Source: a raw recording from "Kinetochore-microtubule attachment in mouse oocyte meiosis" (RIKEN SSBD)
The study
The authors ask how the stability of kinetochore-microtubule attachments is regulated in space and time during meiosis I in mouse oocytes, including how it relates to stretching of the bivalents (paired homologous chromosomes).

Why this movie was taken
It is one of several recordings of oocytes expressing the same two markers, some taken at about 1 min intervals and others at about 19.5 min intervals earlier in meiosis I. Nobody selected it for what it shows, so it may be uneventful. Left: confocal fluorescence, a maximum projection of 35 planes 0.5 µm apart; green is Hec1-mEGFP (outer kinetochore), magenta is tdTomato-CENP-C (inner kinetochore). Right: transmitted light, middle plane only. About 5-6 h into meiosis I; the exact stage at the first frame is not recorded. 32 frames, about 0.995 min apart, 0 to 30.85 min; 0.060 µm per pixel, 27 µm field. No drug treatment is stated; the meaning of "Nuf" in the file name is not explained. Projection hides depth, so spots can overlap. Whole-field jumps are probably re-centring. Images are smoothed, gamma 0.8, with fixed contrast per channel; bleaching is uncorrected. Other signals are not identified by the record.

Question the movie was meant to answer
How are the outer and inner kinetochore markers positioned relative to each other, and how do they move, over this half hour?

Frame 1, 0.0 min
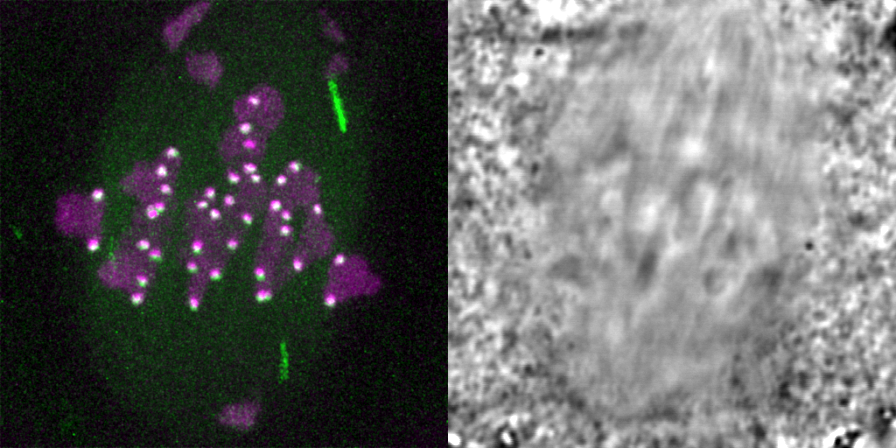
This is the meiosis I spindle of a mouse oocyte, which must separate 20 bivalents, each a pair of homologs held together by chiasmata and arm cohesion. Sister kinetochores usually act as one unit, so a correctly attached bivalent faces opposite poles with its two homologs. CENP-C marks the inner kinetochore at the centromere, and Hec1, part of the NDC80 complex, marks the outer layer that grips microtubule ends. Pulling stretches the bivalent, and in other work phosphorylation of Hec1 by Aurora kinases weakens attachments. The movie tests how the two layers sit and move under that load.

The spindle is already bipolar and elongated: it excludes granular organelles, leaving a clear, faintly fibrous zone. Most bivalents lie in a broad mid-spindle band, many with paired kinetochores separated along the spindle axis. Two at the spindle edges have kinetochores about 2.5-3 µm apart, with chromatin bulging outward, consistent with bi-orientation and tension. At least one bivalent appears to lie off the band toward one pole, so alignment looks incomplete, suggesting prometaphase to early metaphase. Hec1 and CENP-C largely overlap at kinetochores. The exception is the innermost of three off-band CENP-C spots, which shows hardly any Hec1 here; one frame cannot tell loss from a sampling gap between channels. The Hec1-channel rods, and the tdTomato-channel bodies near the poles that lack kinetochore spots, remain unidentified.

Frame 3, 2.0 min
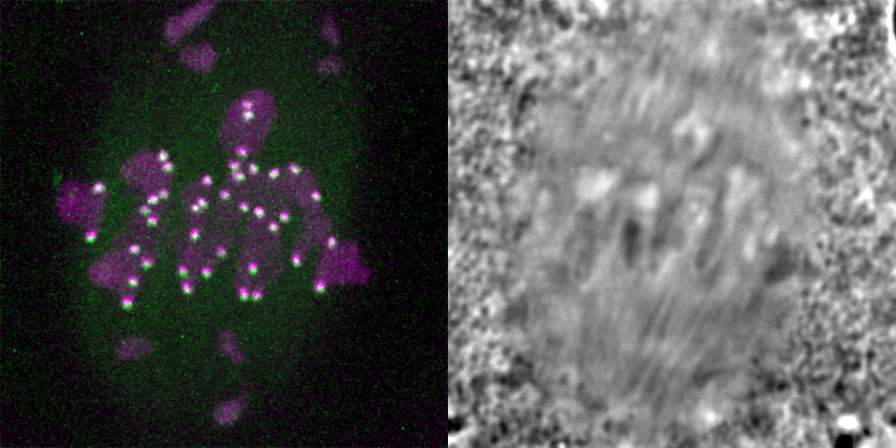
The bivalents remain under tension in a bipolar spindle, with no sign of anaphase starting. The two edge bivalents keep their kinetochores about 3 µm apart along the spindle axis, a spacing that changes little and is consistent with sustained opposing pull. In the band, kinetochores rearrange modestly from minute to minute, probably through microtubule growth and shrinkage.

The off-band chromatin is more dynamic. Its outermost and innermost kinetochores both travel roughly 0.5-1 µm toward the band while staying 2.6-2.9 µm apart, so they could be the two ends of one stretched bivalent translating under load. The middle, Hec1-rich spot hardly follows, so its distance from the outermost shrinks from about 1.7 to 0.6 µm. That closing therefore looks like one kinetochore being approached by another rather than a bivalent relaxing, although projection leaves the pairing uncertain. The innermost kinetochore, almost without Hec1 at 0 min, shows it again by 1 min, which argues against a lasting loss. At several kinetochores on the opposite side, Hec1 lies slightly poleward of CENP-C, as expected of the outer layer, though channel offset could contribute.

The Hec1-channel rods are gone by 1 min, so they were probably not stable spindle structures. Extra tdTomato bodies now visible may simply have entered the imaged volume.

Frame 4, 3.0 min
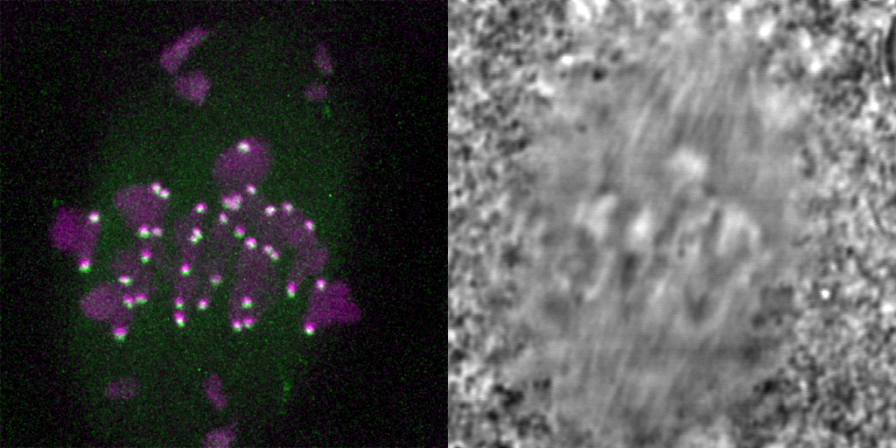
The spindle is still adjusting individual bivalents, with no sign of anaphase. Once the common displacement of the field is discounted, the off-band chromatin has moved about 0.5-0.7 µm toward the mid-spindle band. Its two outermost Hec1/CENP-C spots no longer resolve separately. This may be a step of congression, but one interval cannot distinguish it from a transient excursion, and projection overlap could explain the merged spots.

One edge bivalent also moves, shifting roughly 0.7 µm relative to its neighbours toward the pole opposite the off-band chromatin. Both its kinetochores travel together, staying about 2.7-2.8 µm apart, so it translates without relaxing. This would fit one kinetochore fibre shortening while the other lengthens, though microtubule dynamics are not seen directly. The other edge bivalent holds near 3 µm. Hec1 remains mostly coincident with CENP-C, with a slight poleward offset again clearest on one side, so channel misregistration is still possible.

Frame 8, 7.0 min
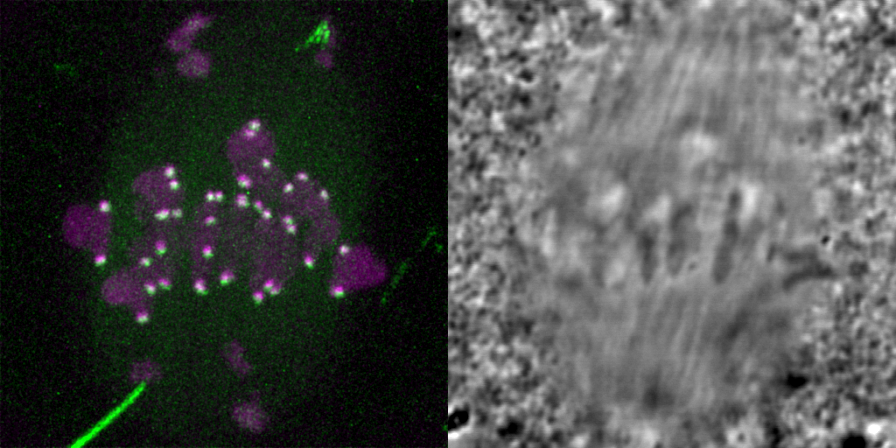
The spindle's chromosomes turn by roughly 7°, mostly between 5 and 7 min, without loosening the bivalents. Both edge bivalents, the row joining them and the polar tdTomato bodies tilt the same way, the bodies by about 5°, so this is largely a rotation of the whole spindle. Cortical or cytoplasmic forces may be turning it. The edge bivalents still hold their kinetochores about 3.2 and 2.6 µm apart, so opposing pull persists and anaphase has not begun.

The off-band bivalent continues inward, its outermost and innermost kinetochores moving about another 0.6-0.8 µm toward the band while staying close to 2.9 µm apart. The Hec1-rich middle kinetochore barely moves with them. By 7 min, and probably already at 5 min, it lies about 0.6 µm poleward of the Hec1-poor kinetochore that was outermost at 2 min, so their merging was one passing the other in projection. That makes these two unlikely to be the homologs of one stretched pair, and favours a second bivalent there.

Hec1-channel rods reappear, mostly outside the spindle, and one reaches about 6 µm. They could be filamentous assemblies of excess Hec1, possibly carried by the cytoplasm; they are not kinetochores, where Hec1 and CENP-C still largely coincide.

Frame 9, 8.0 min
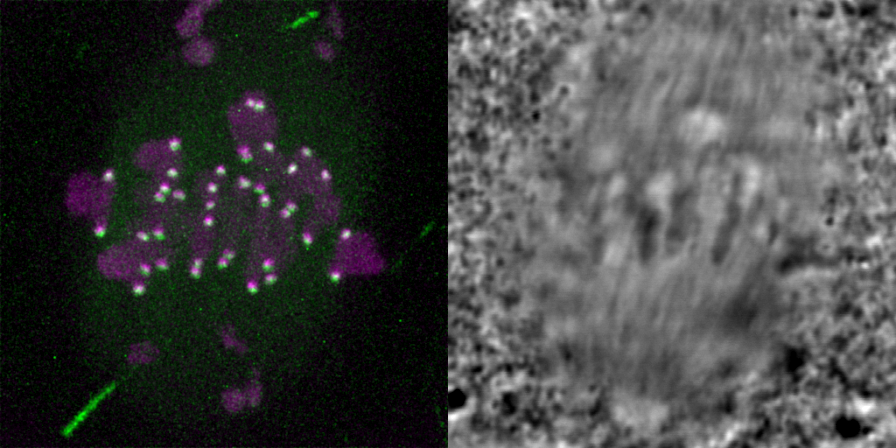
The spindle turns back. The row joining the two edge bivalents tilts by about 3.5°, both of their kinetochore axes by roughly 5-8° and the polar tdTomato bodies by about 2°, all opposite to the turn that ended at 7 min. Discounting the shared displacement of the field, this is mostly a whole-spindle rocking movement; what drives it is not visible.

The bivalents ride it without losing tension. The edge pairs hold at about 3.4 and 2.6 µm, so opposing pull probably continues and there is no sign of anaphase.

The off-band bivalent reverses too: its end kinetochores shift about 0.5 µm poleward relative to the edge bivalents, still close to 3.0 µm apart, so the inward run up to 7 min was not steady congression. The Hec1-rich kinetochore hardly moves along the axis. It now lies beside the Hec1-poor outermost one, about 0.6 µm away across the spindle axis, as expected if one is passing the other. Kinetochores of two bivalents overlapping in projection explain this better than sisters of one homolog.

The long Hec1-channel rod no longer reaches the tdTomato body beside it, which argues against stable attachment between them.

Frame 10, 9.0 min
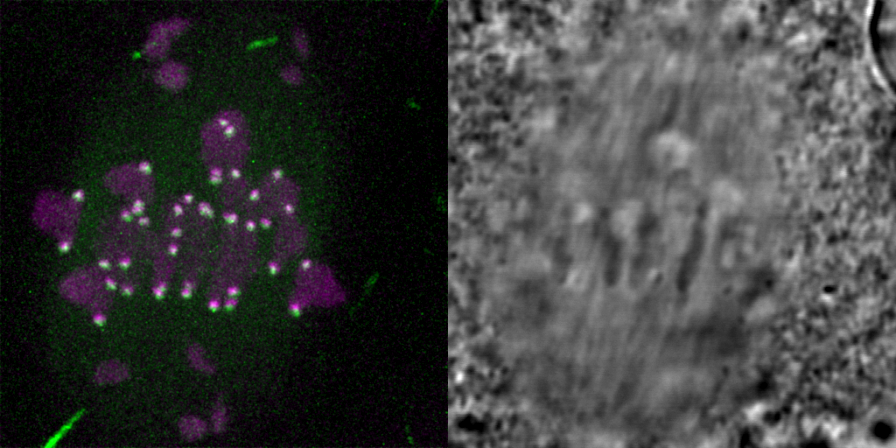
The spindle goes on turning back toward the orientation it had at 3-4 min, more slowly at its poles than the chromosome row suggests, and its bivalents stay stretched. Once the shared field displacement is discounted, the row joining the edge bivalents tilts by almost 4° more, while the polar tdTomato bodies tilt by only about 1°. One edge bivalent's kinetochore axis tilts about 6° and the other's hardly changes, so small individual adjustments are superimposed on the whole-spindle turn. Their kinetochores remain about 3.2 and 2.8 µm apart, probably under sustained opposing pull, with no anaphase.

The off-band bivalent keeps moving away from the band: its Hec1-poor outermost kinetochore and its innermost one shift poleward together by about another 0.3-0.6 µm, still about 3.0 µm apart. The Hec1-rich kinetochore moves less, so the outermost again lies poleward of it, about 0.6 µm away. One pair of kinetochores has thus gone past a third and back without changing its own spacing. That supports a stretched, probably bi-oriented bivalent overlapped in projection by a kinetochore of another, rather than resolved sister kinetochores on one homolog, although projection still leaves the pairing unproven.

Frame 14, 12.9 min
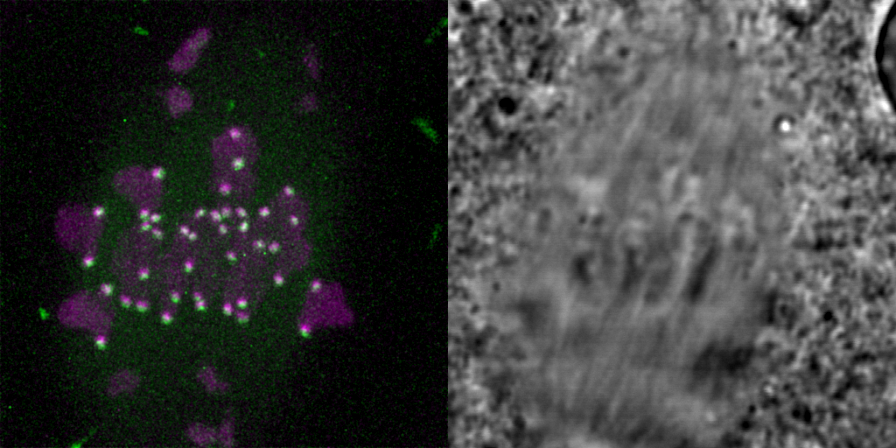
The spindle has nearly stopped turning: the edge-bivalent row tilts only about 2° more in four minutes and the polar tdTomato bodies scarcely reorient. Its edge bivalents still hold their kinetochores about 3.2 and 2.7 µm apart, probably under continuing opposing pull, and anaphase has not begun.

The off-band bivalent completes its return poleward. By 10 min its outermost and innermost Hec1/CENP-C spots have both moved about another 0.6 µm away from the band, undoing most of the inward run that ended at 7 min, while the Hec1-rich middle spot shifts about 0.4 µm toward the band. The outermost and middle spots therefore separate from about 0.6 to 1.5 µm along the spindle axis, then reach roughly 1.8 µm. The chromatin lengthens, with three spots almost in line over about 3.4 µm, without congressing.

Opposite movements of the pair and the middle spot fit two bivalents overlapping in projection, with the pair probably oscillating as one fibre shortens and the other lengthens. Sisters pulled apart by faulty attachment, or rotation of a tilted pair, explain the shared movement of the two ends less well. Hec1 still largely overlaps CENP-C, so the change separates whole kinetochores rather than their layers.

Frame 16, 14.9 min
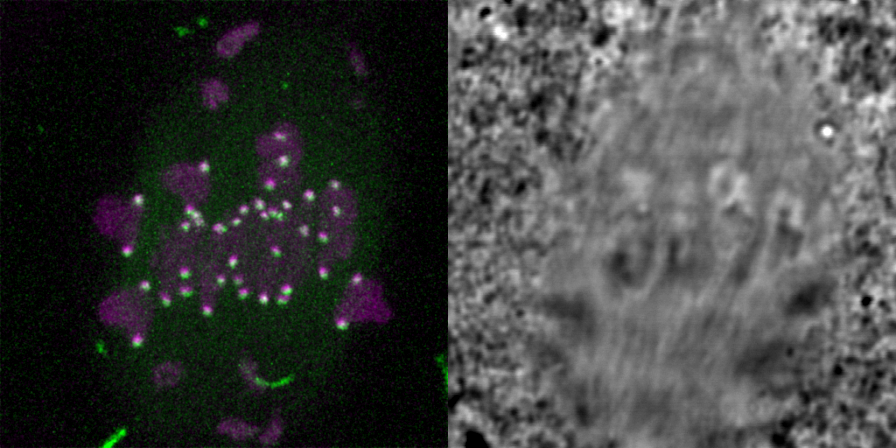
The spindle still holds its bivalents under steady load, and the poleward excursion of the off-band chromatin partly reverses. Its outermost Hec1/CENP-C spot moves about 0.5 µm back toward the band relative to the edge bivalents. Its spacing from the middle spot falls from 1.9 to about 1.4 µm by 13.9 min, then stays near 1.5 µm, while the innermost spot remains about 1.6 µm beyond. This looks like a kinetochore excursion rather than progressive separation, probably from changing fibre length or tilt in depth. The outermost spot now broadens across the spindle axis, perhaps as partly resolved sisters, but projection leaves its pairing unproven.

The edge bivalents stay about 3.3 and 2.8 µm long, tilting only slightly, so opposing pull probably persists and anaphase has not begun. In the band, most kinetochores lie toward one pole or the other, with a few between, consistent with widespread bi-orientation. Hec1 and CENP-C remain together.

A curved Hec1-channel rod appears beside a polar tdTomato body, suggesting a flexible assembly, though it may lie above or below the spindle.

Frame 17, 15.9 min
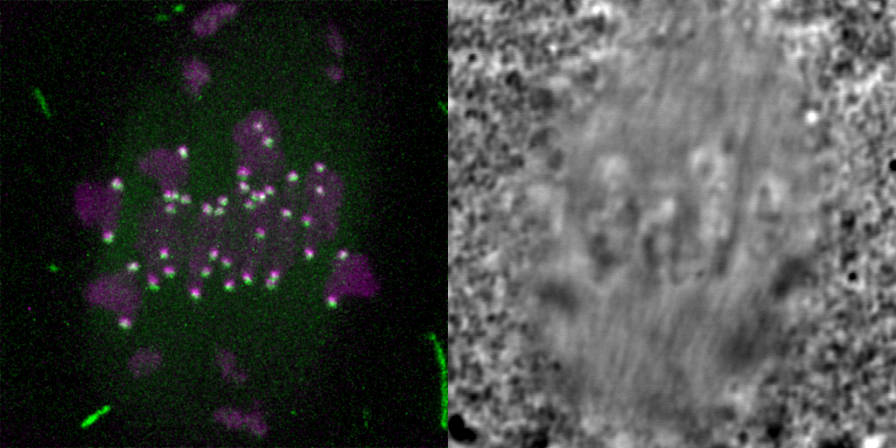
The spindle keeps its edge bivalents stretched, at about 3.3 and 2.9 µm between kinetochores, while the off-band kinetochores keep shifting. Once the shared field displacement is discounted, the outermost Hec1/CENP-C spot moves about another 0.5 µm toward the band, and the innermost moves by a similar amount. The middle spot hardly moves, so its distance to the outermost falls from 1.5 to 1.1 µm and its distance to the innermost rises from 1.7 to about 2.3 µm.

The outermost and innermost spots stay close to 3.0 µm apart. This repeats their shared movement up to 10 min and again fits the two ends of one bivalent, shifting together under load past a kinetochore of another. Tilt in depth remains possible, and a single interval cannot establish congression.

Hec1 remains with CENP-C at each kinetochore. The curved Hec1-channel rod has left the polar tdTomato body, arguing against stable attachment there, and anaphase has not begun.

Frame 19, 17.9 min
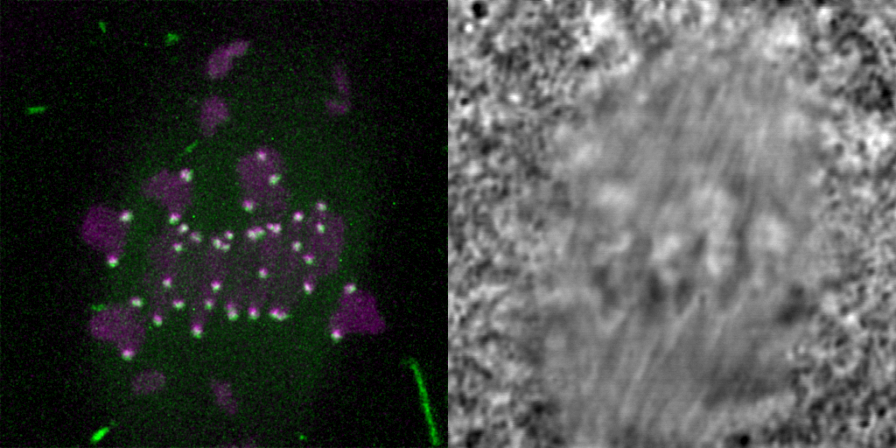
The spindle moves bivalents along its axis while keeping them stretched. Relative to the edge bivalents and the band, the outermost and innermost off-band Hec1/CENP-C spots travel about 0.4-0.6 µm poleward together by 16.9 min, then return most of the way toward the band. The middle spot drifts slightly the other way in the first minute. This repeated co-movement, at about 2.9-3.2 µm spacing, strengthens the idea that the two are one bivalent's ends, probably with one fibre shortening as the other lengthens. The inward step at 15.9 min therefore looks like part of an oscillation rather than congression.

A neighbouring bivalent, now clearer beside its chromatin, also shifts about 0.5 µm poleward, spread over the two minutes. Its likely kinetochore pair keeps a 2.6-2.7 µm spacing.

The spindle fibres and several kinetochore axes tilt by a few degrees. One edge bivalent shortens by some tenths of a micrometre while the other stays near 2.9 µm, so tilt in depth could explain this as well as lower tension. Hec1 stays with CENP-C, and anaphase has not begun.

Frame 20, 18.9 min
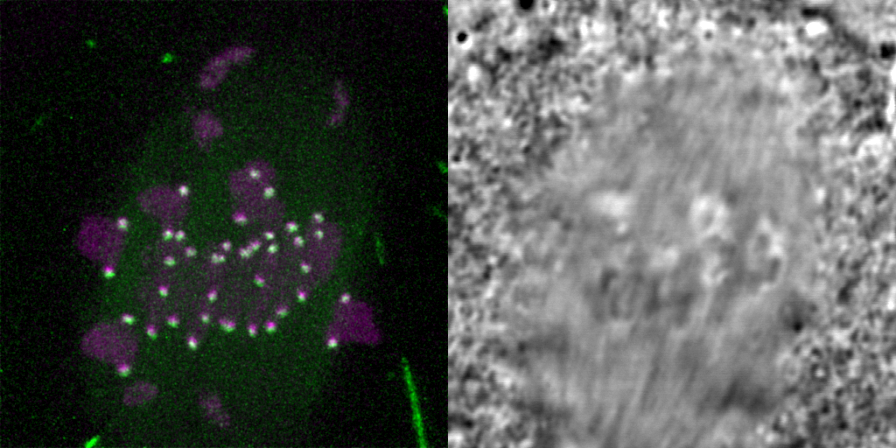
The spindle keeps repositioning bivalents individually while most of the band simply follows the shared field displacement. The bivalent that shifted poleward by 16.9 min goes partly back toward the band, by roughly 0.3-0.5 µm, with its likely kinetochores still about 2.8 µm apart. Its move was therefore an excursion too, probably from uneven growth and shortening of opposing fibres.

The outermost off-band Hec1/CENP-C spot also moves about 0.5 µm inward, but the innermost moves only about 0.1-0.2 µm that way, so their spacing falls from 3.1 to 2.8 µm. This slightly weakens the one-bivalent reading, although lower stretch or tilt in depth could also explain it. One edge bivalent translates about 0.4 µm toward the opposite pole, tilts by 5° and measures 3.0 µm; the other holds at 2.9 µm.

In transmitted light, two chromatin masses now look ring-like and the fibres look less slanted. A changed depth within the spindle is likelier than remodelling, because the kinetochore axes did not turn together. Hec1 stays with CENP-C, without anaphase.

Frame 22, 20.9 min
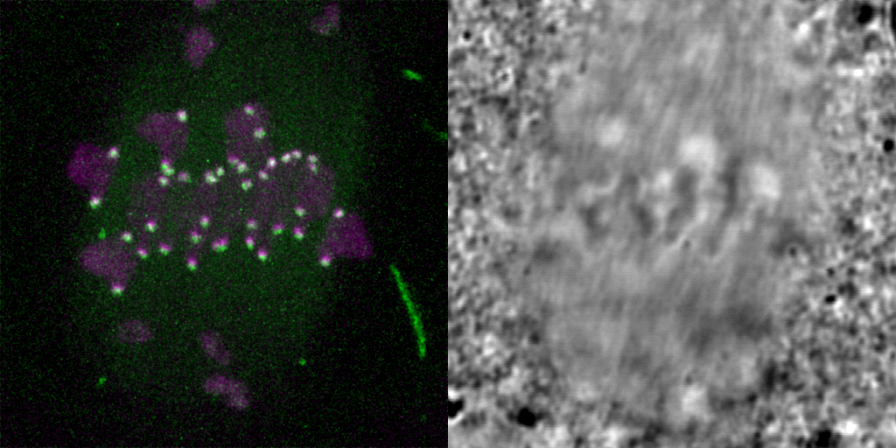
The spindle draws its off-band chromosomes toward the mid-spindle band, and its bivalents stay under probable load. Discounting the shared field jump, all three off-band Hec1/CENP-C spots move inward by about 0.6-1.0 µm, mostly after 19.9 min. The middle spot, earlier largely independent, now travels with the others, so its pairing is less clear. The outermost-innermost spacing recovers from 2.8 to 3.1 µm, making lasting relaxation at 18.9 min unlikely. This could be another oscillation, the start of congression, or tilt in depth.

One edge bivalent moves about 0.6 µm the same way, mainly in the first minute, at 3.0-3.2 µm spacing; the bivalent at the opposite edge measures 2.8-3.0 µm. In the band, the kinetochores form two clearer rows facing opposite poles, with fewer between, consistent with widespread bi-orientation.

The chromatin rings now look solid beside axis-aligned rods, favouring changed depth over remodelling. Hec1 stays with CENP-C, and homologs have not separated.

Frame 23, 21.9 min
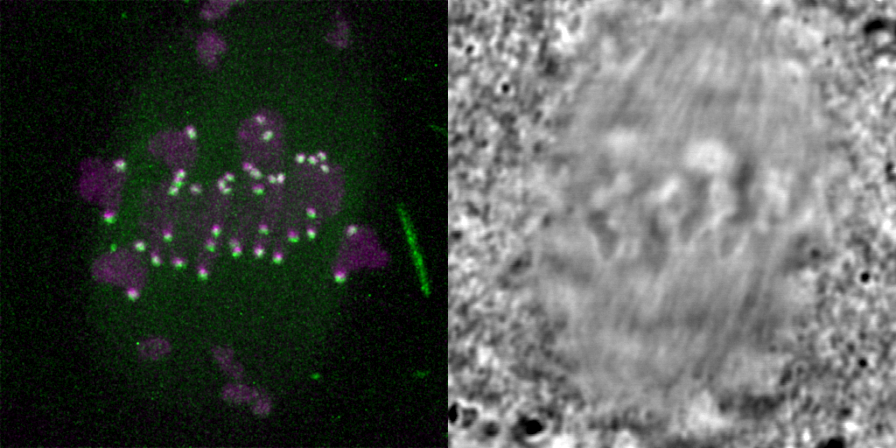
The spindle is still moving whole bivalents to and fro along its axis, and the two rows of the band lose some of their order. Beside one edge bivalent, a group of four kinetochores moves about 0.6-0.9 µm relative to it, toward the off-band pole. Two opposite-row kinetochores, their likely partners, move similarly. Bivalents there probably translate together without relaxing, as one set of fibres shortens and the other lengthens, although fibres cannot be matched to kinetochores here.

The off-band inward movement does not continue. The outermost and innermost Hec1/CENP-C spots slip back roughly 0.3-0.4 µm relative to the edge bivalents, keeping about 3.0 µm between them. The middle spot shifts farther and closes to 1.1 µm from the outermost. This favours oscillation over congression at 20.9 min and makes the middle spot look independent again, though depth tilt remains possible.

The edge bivalents hold at about 3.1 and 3.0 µm, one tilting by 8°, so tension probably persists. Hec1 stays with CENP-C, without anaphase.

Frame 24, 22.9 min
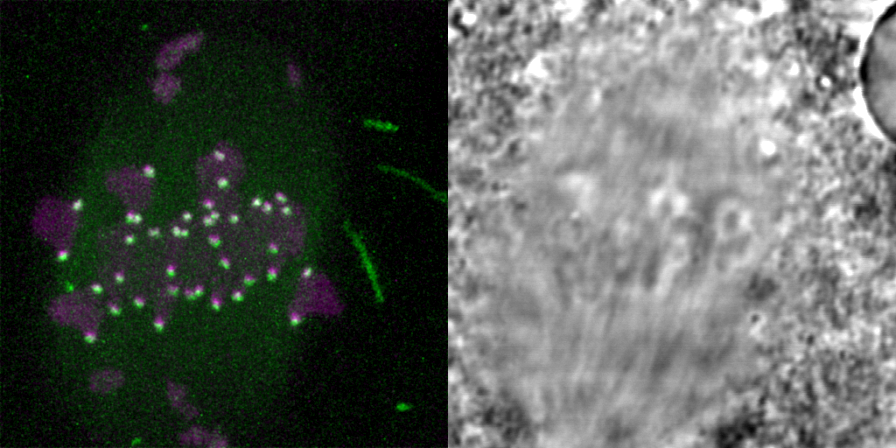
The spindle keeps its bivalents loaded while individual chromosomes go on shifting along its axis. Discounting a field jump of about 3.7 µm, which probably also brought the large round body into transmitted-light view, the edge bivalents hardly move. Their kinetochores stay about 3.2 and 3.0 µm apart, probably under opposing pull.

The off-band kinetochores diverge: the outermost Hec1/CENP-C spot slips about 0.4 µm poleward and the innermost about 0.2 µm the same way, staying near 3.0 µm apart. The middle spot moves about 0.4 µm toward the band, so its distance from the outermost widens from about 1 to 1.7 µm. This favours a separate bivalent for the middle spot, though pairing remains unproven.

The four-kinetochore group mostly keeps its displaced position, without a clear return yet. Several opposite-row kinetochores move 0.5-0.8 µm away from mid-spindle, and one upper-row kinetochore shifts similarly, suggesting whole-bivalent movement. Hec1 stays with CENP-C, and anaphase has not begun.

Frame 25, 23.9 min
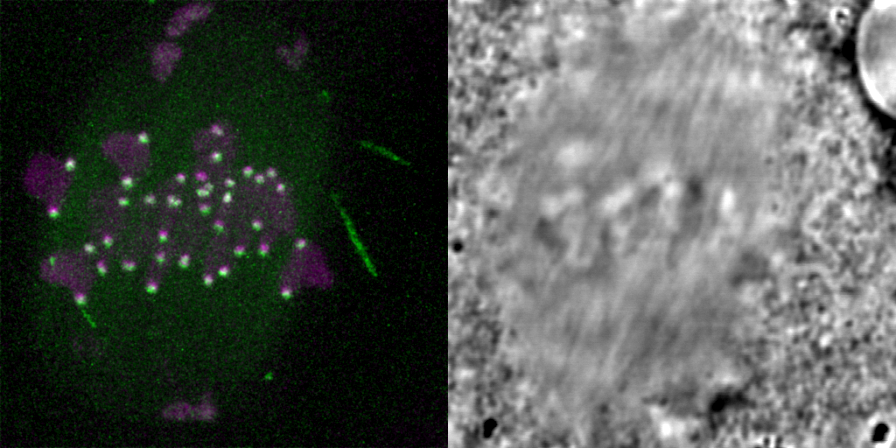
The spindle turns again as a unit, by roughly 3-4°, carrying its bivalents without loosening them. After discounting the shared displacement of about 2 µm, chromosomes on opposite sides shift in opposite directions along the spindle axis. The tdTomato bodies at the two poles move oppositely across it, as expected for rotation. The edge bivalents hold their kinetochores about 3.1 µm apart, so opposing pull probably persists. What turns the spindle is not visible.

Allowing for this turn, the three off-band spots nearly ride along together, with only small spacing changes (outermost-middle about 1.5 µm, outermost-innermost 2.9 µm). This interval neither separates the middle spot's motion from the others nor shows further congression.

A thin Hec1-channel rod now lies beside a kinetochore of a bivalent near the spindle edge, but may only overlap it in projection. The long rod outside tilts opposite to the spindle, arguing against rigid coupling. Hec1 stays with CENP-C at all but the innermost off-band kinetochore, whose CENP-C is clear but whose Hec1 is nearly absent in this frame, as at 0 min. It carried Hec1 a minute earlier, so a sampling gap between the two channels is likelier than loss. Homologs have not separated.

